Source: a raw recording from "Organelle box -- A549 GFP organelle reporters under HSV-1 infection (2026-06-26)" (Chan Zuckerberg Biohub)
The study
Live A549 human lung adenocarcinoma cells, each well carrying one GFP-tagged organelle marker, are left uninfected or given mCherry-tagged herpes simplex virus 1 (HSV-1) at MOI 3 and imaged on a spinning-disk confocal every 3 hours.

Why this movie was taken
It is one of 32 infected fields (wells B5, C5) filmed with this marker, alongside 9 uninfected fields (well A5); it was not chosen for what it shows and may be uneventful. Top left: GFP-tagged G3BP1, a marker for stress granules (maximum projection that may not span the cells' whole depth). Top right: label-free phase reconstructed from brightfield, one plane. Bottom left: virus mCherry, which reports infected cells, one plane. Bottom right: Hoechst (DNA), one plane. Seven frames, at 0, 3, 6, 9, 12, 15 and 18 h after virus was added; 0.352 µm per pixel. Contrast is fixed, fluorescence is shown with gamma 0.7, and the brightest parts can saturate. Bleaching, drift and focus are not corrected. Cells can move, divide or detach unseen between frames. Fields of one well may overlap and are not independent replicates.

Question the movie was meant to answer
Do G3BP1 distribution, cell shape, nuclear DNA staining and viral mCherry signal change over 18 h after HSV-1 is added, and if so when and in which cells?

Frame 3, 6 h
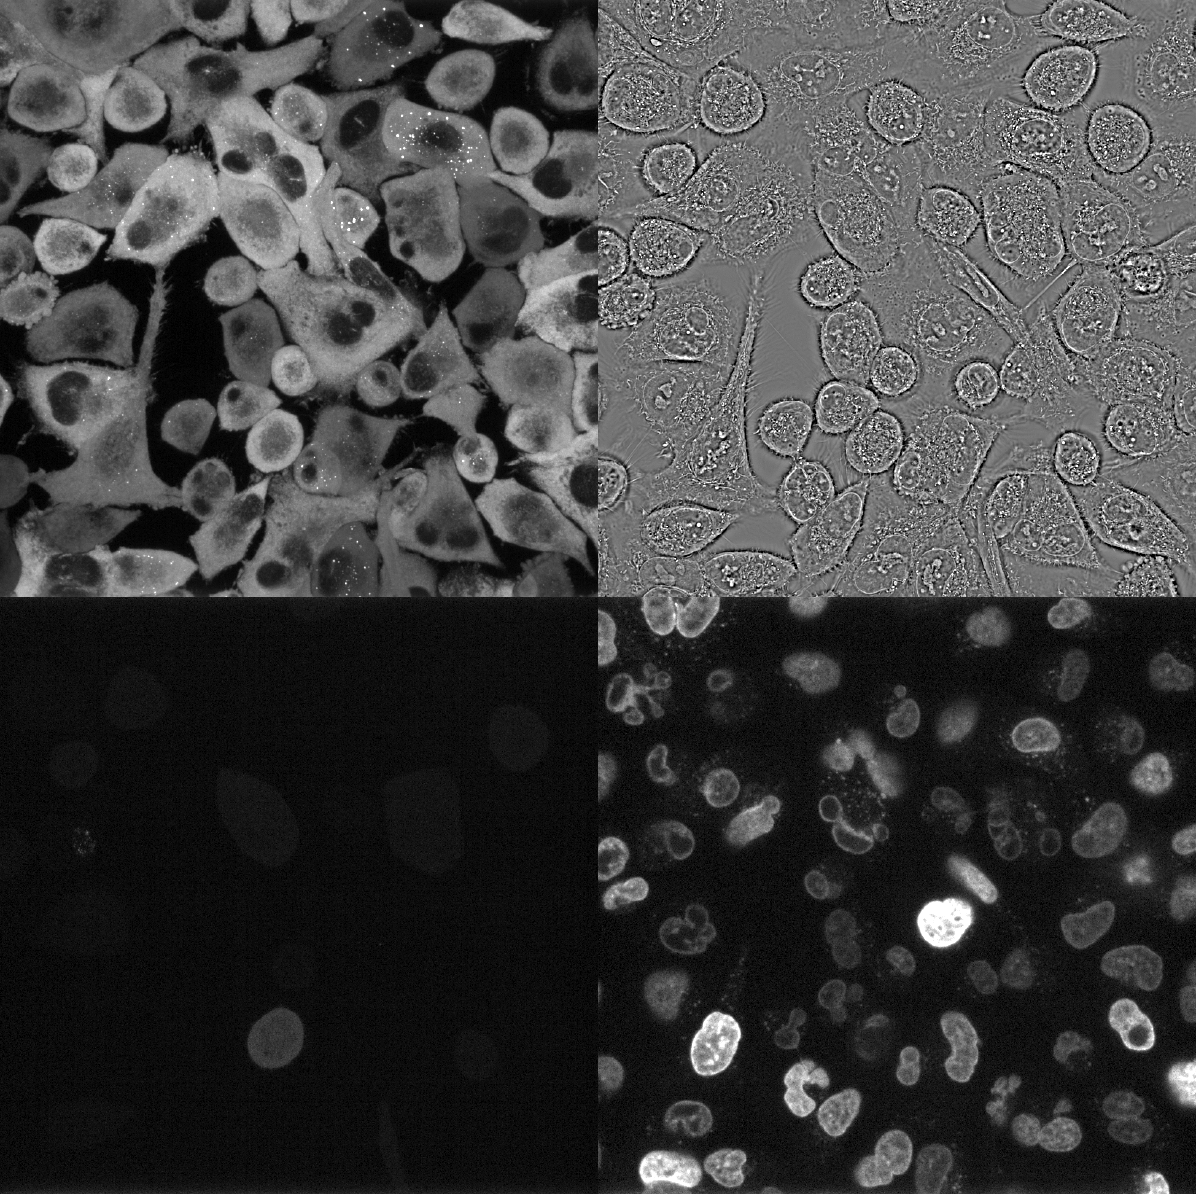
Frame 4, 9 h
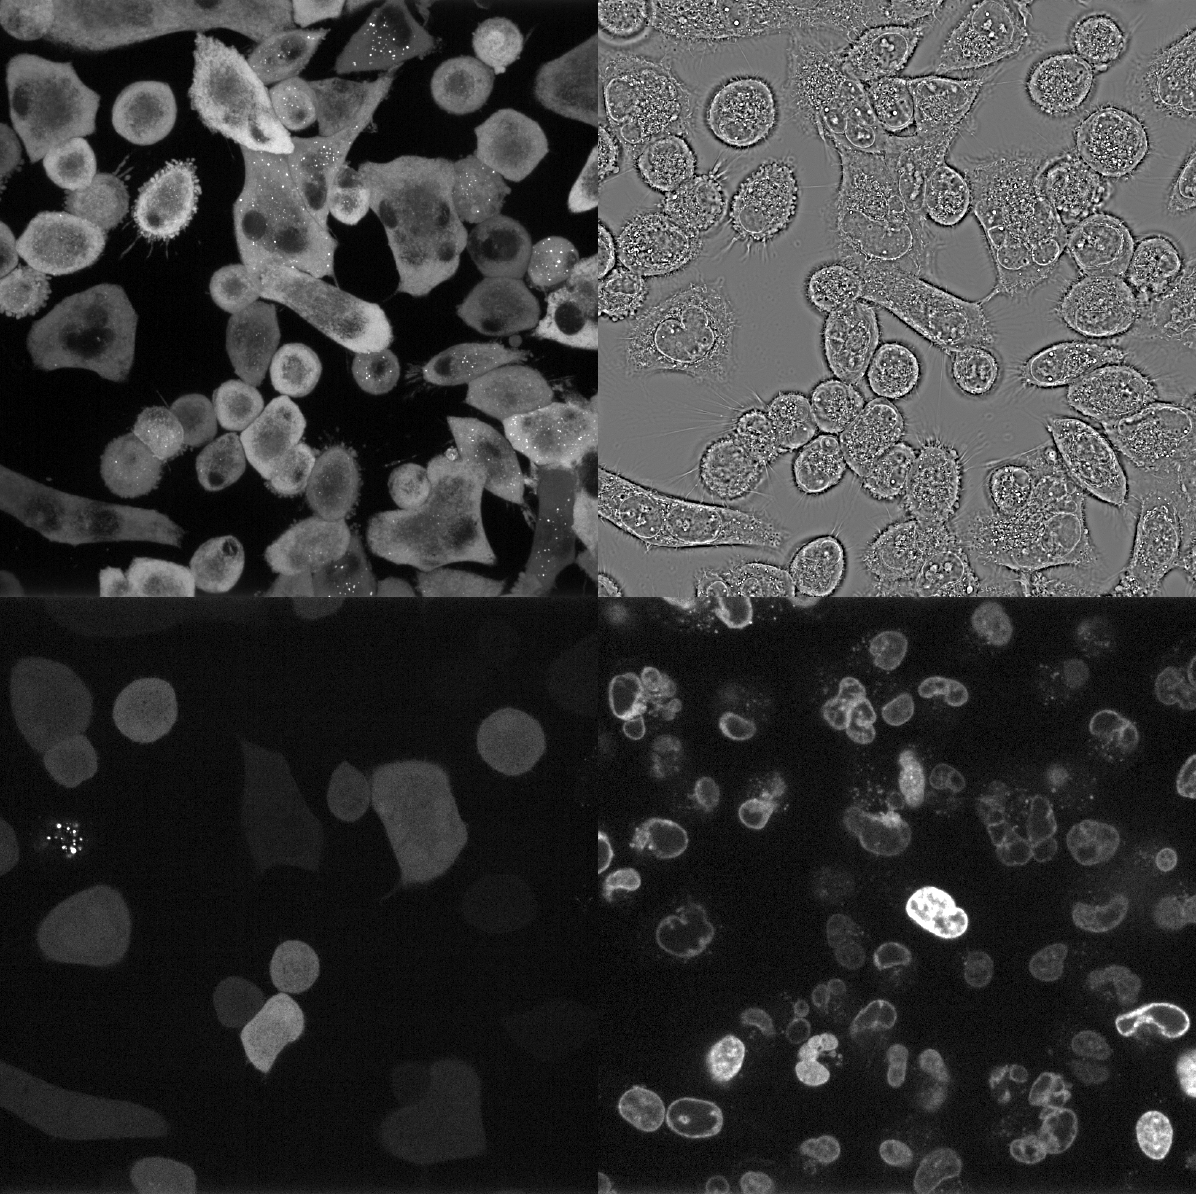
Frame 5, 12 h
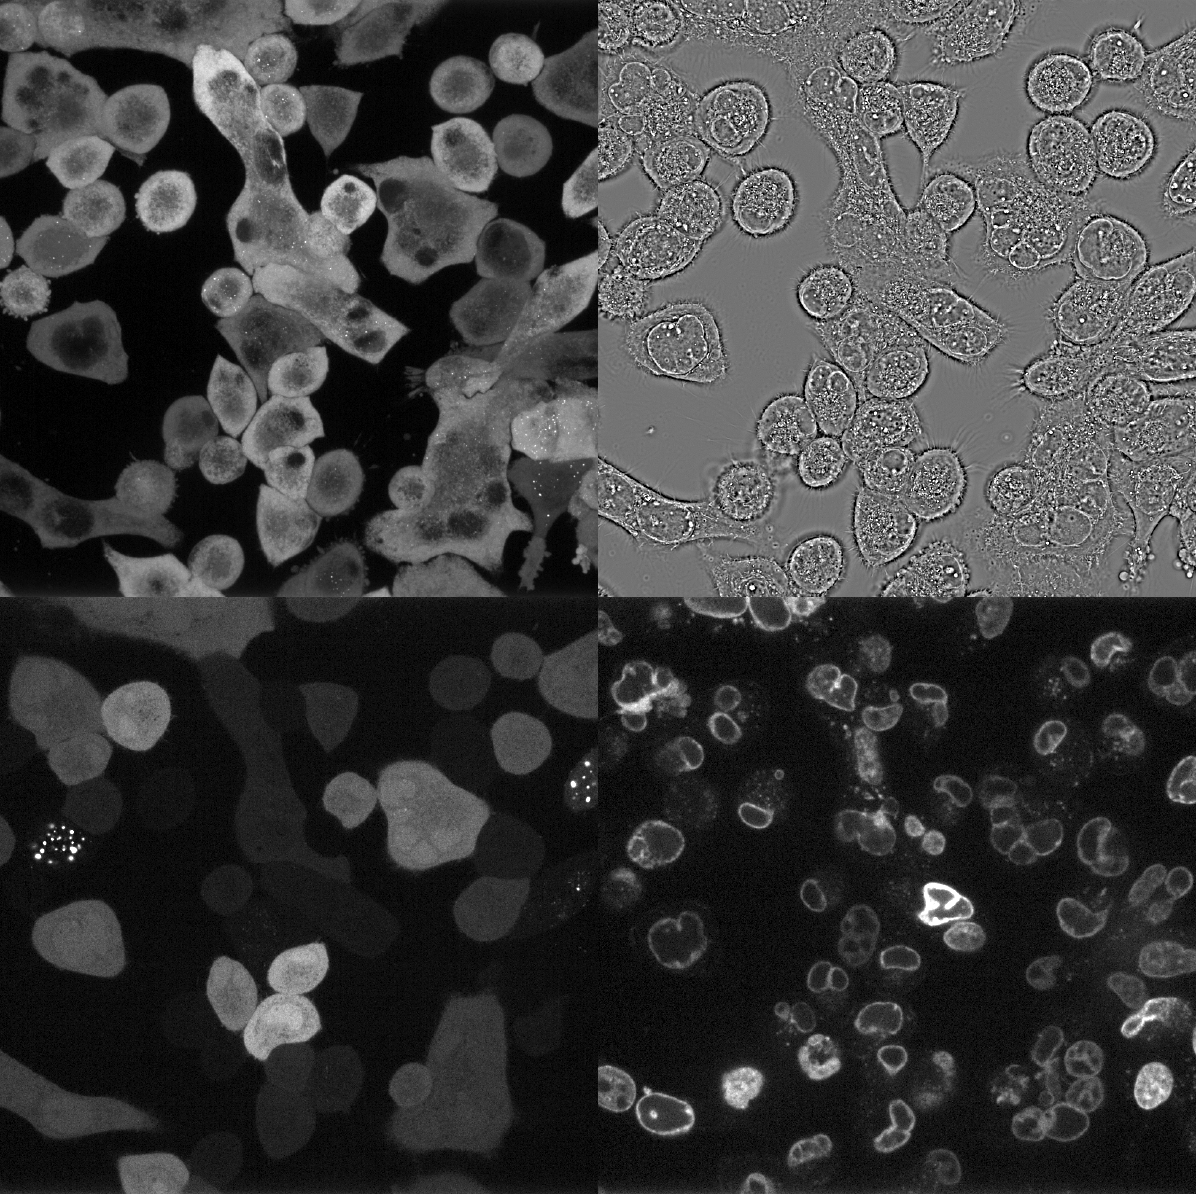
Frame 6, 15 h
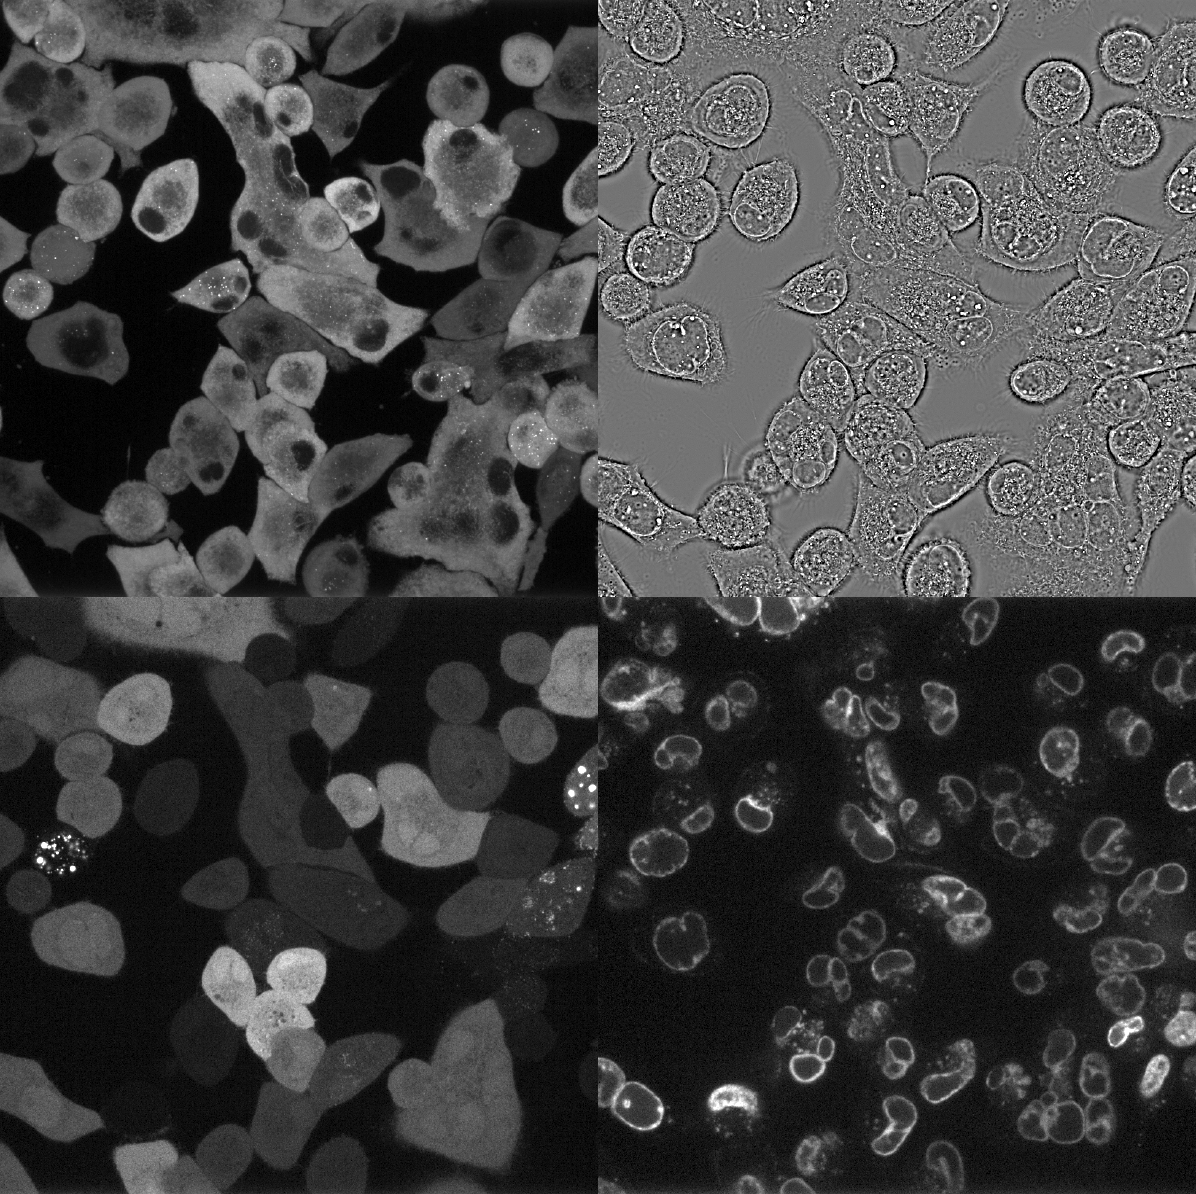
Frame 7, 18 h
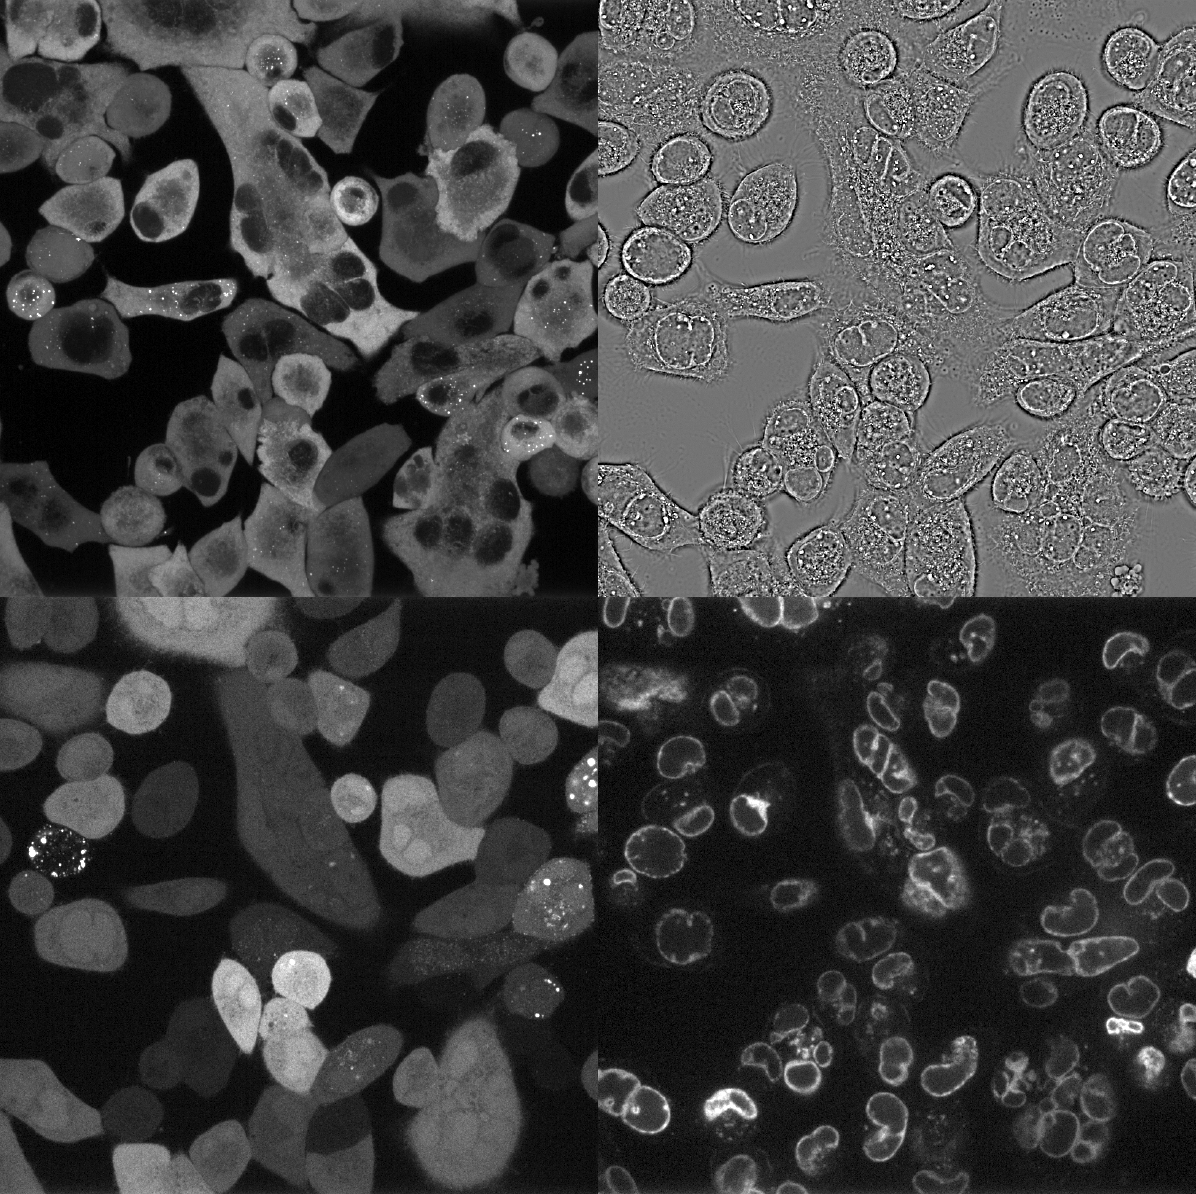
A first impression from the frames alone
Fusion does not follow viral reporter level: dim cells merge while the brightest touching cells stay separate. Seen: the long body forms between 9 and 12 h from cells with little or faint mCherry and takes in another neighbour by 18 h. The three or four brightest mCherry cells touch each other from 9 h, yet at 18 h they still show borders and different mCherry levels. Established: HSV-1 fusion needs gB, gD and gH/gL at the surface plus a receptor on the partner, and infected cells can become poor fusion partners, for example as gD removes receptors from the surface. Inference: fusion may favour a pair in which one cell is newly infected or uninfected and still carries receptor, or flat cells with broad contacts, over two late-infected rounded cells. This rests on one cluster and one body.

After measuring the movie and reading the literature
Fusing infected pairs were dimmer than separate ones
In 24 hand-picked contacts between cells infected with herpes simplex virus 1, the six pairs that merged carried less viral fluorescence than the 18 that kept their borders, but ten of 15 contacts with a dim partner did not merge, so a dim neighbour is not enough, and infection age, visibility and cell shape were not separated.

HSV-1 makes cells fuse when a cell displaying viral glycoproteins meets one with a receptor. The first reader saw a dim body grow by mergers while the brightest touching cells stayed apart, and proposed that fusion favours new or uninfected partners.

The test that proposal most needs did not support it. In 24 contacts picked by eye in four infected fields, 5 of 15 with a fainter partner below 50 merged, against 1 of 9 others (p = 0.35); none of four with both cells at or above 100 merged, too few to tell (p = 0.54). Merged pairs were dimmer overall: median brighter partner 45 against 185. That trend runs opposite to the first reader's refutation condition, but pairs were unblinded, not independent and not matched for time, and all cells are dim early.

The long body is real. At 9 h mCherry steps between the founder and a cell near background; at 12 h it is uniform along both while GFP evens out more slowly. A second step at 15 h vanishes by 18 h. mCherry is single-plane, so its flattening argues against simple overlap. The founder was already positive at 6 h, and mixing dilutes it.

The cluster holds at two of three contacts; the third overlaps in projection. Levels converge to 480-580 rather than staying different. Nor are merged bodies always dim: one reached 278, another large body was 371.

Mergers occur in two of three other infected movies. Both controls lack mCherry, so the same criterion cannot be applied there, and their nuclei are already multilobed.

For mutual resistance the best case is one pair of large flat bright bodies in B_5_6, unmixed at 15 and 18 h by GFP. Against a simple rule, ten of 15 dim-partner contacts kept borders (five without suspected overlap), one of them from 9 to 18 h, and one merger joined two positive cells.

What is seen: mergers, persistent borders and their reporter levels. What is untested: cause. Receptor, gD and gB were not imaged; infection age, ease of detection and shape remain rivals. GFP is a maximum projection, so some kept borders may be overlap (7 of 18 flagged); three-hour gaps hide order, and one plane misses contacts elsewhere.

The record has no paper. The nearest opened paper reports a syncytial gB mutant preferring uninfected neighbours (PMC5962101); nectin1 loss by 6 h is known in keratinocytes (PMC10950026), though gD-independent exclusion may not need receptor loss (PMC9241892). What remains is a small live per-pair description of a known kind.

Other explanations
1. Time and detection bias (about 35 % as the main cause): all cells are dim early, 3 of 6 mergers followed the 9 h frame, and mergers with a dark cell are easiest to see. I did not match by time. Unfused neighbours also converge in mCherry (C_5_4 pair 43/98 at 15 h, 93/123 at 18 h with separate GFP outlines). Against: bright-bright borders are seen directly in GFP.

2. Dilution by fusion: certain to contribute to the long body's dimness; cannot explain bright cells staying apart or levels measured before merging.

3. Shape and contact (about 15 %): most merging bodies are flat, most cluster cells rounded. Contact length and shape were not measured per pair. One counterexample: the two flat bodies.

4. Projection overlap: unlikely for the long body, where single-plane mCherry becomes uniform along it and GFP evens out; likely for some kept pairs, hence 7 of 18 flagged.

5. Constitutive multinucleation: uninfected cells have lobed or multiple GFP-dark nuclear profiles from 0 h, so nuclear number is not used as proof.

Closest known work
PMC5962101 (opened, selected passages): nearest. The gB.A855V syncytial mutant prefers to drive fusion with adjacent uninfected cells, so baseline fusion is higher at lower MOI; cell fusion is said to occur rarely in HSV-1 infections. Same: partner preference. Differs: Vero cells, mutant virus, fixed or population assays. What is left as new: only a small live, per-pair description in A549 cells, with kept contacts counted too.
PMC10950026 (opened, selected passages): newly made gD removes nectin1 from keratinocytes from about 2 h, complete by 6 h, and gD-dependent block of superinfection follows that timing. Differs: virus entry, not cell-cell fusion. If A549 behaved alike, receptor loss would be early, before most mCherry; not tested here.
PMC9241892 (opened, selected passages): argues gD-independent exclusion does not depend on surface receptor loss; a caution.
PMC8472851 (opened, selected passages): review of the fusion glycoproteins and of spread from infected to uninfected cells by fusion.
PMC4810564 (not opened, opening text only): gD-independent superinfection exclusion.
PMC12153267 (not opened, opening text only): heterogeneous late reporter in HSV-1-infected cells.

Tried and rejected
Patch segmentation to correlate mCherry with body size: correlation -0.07 to 0.26, but it over-segmented bodies and lumped the cluster, so unused. Threshold flooding of the cluster merged its cells, so no per-cell integrated mCherry. mCherry equalisation alone as fusion criterion: rejected because unfused C_5_4 and B_5_0 pairs converge. A B_5_0 candidate near (180,230), 15-18 h, left out as possible overlap. GFP-dark nuclei counts rejected. Dim-partner threshold test at 50, 100 and 150, with and without flagged pairs: none separated merged from kept, p 0.24-0.55; the level comparison did, but after choosing pairs by eye. Not done: all touching pairs, all 32 fields, blinding, time matching, contact length.

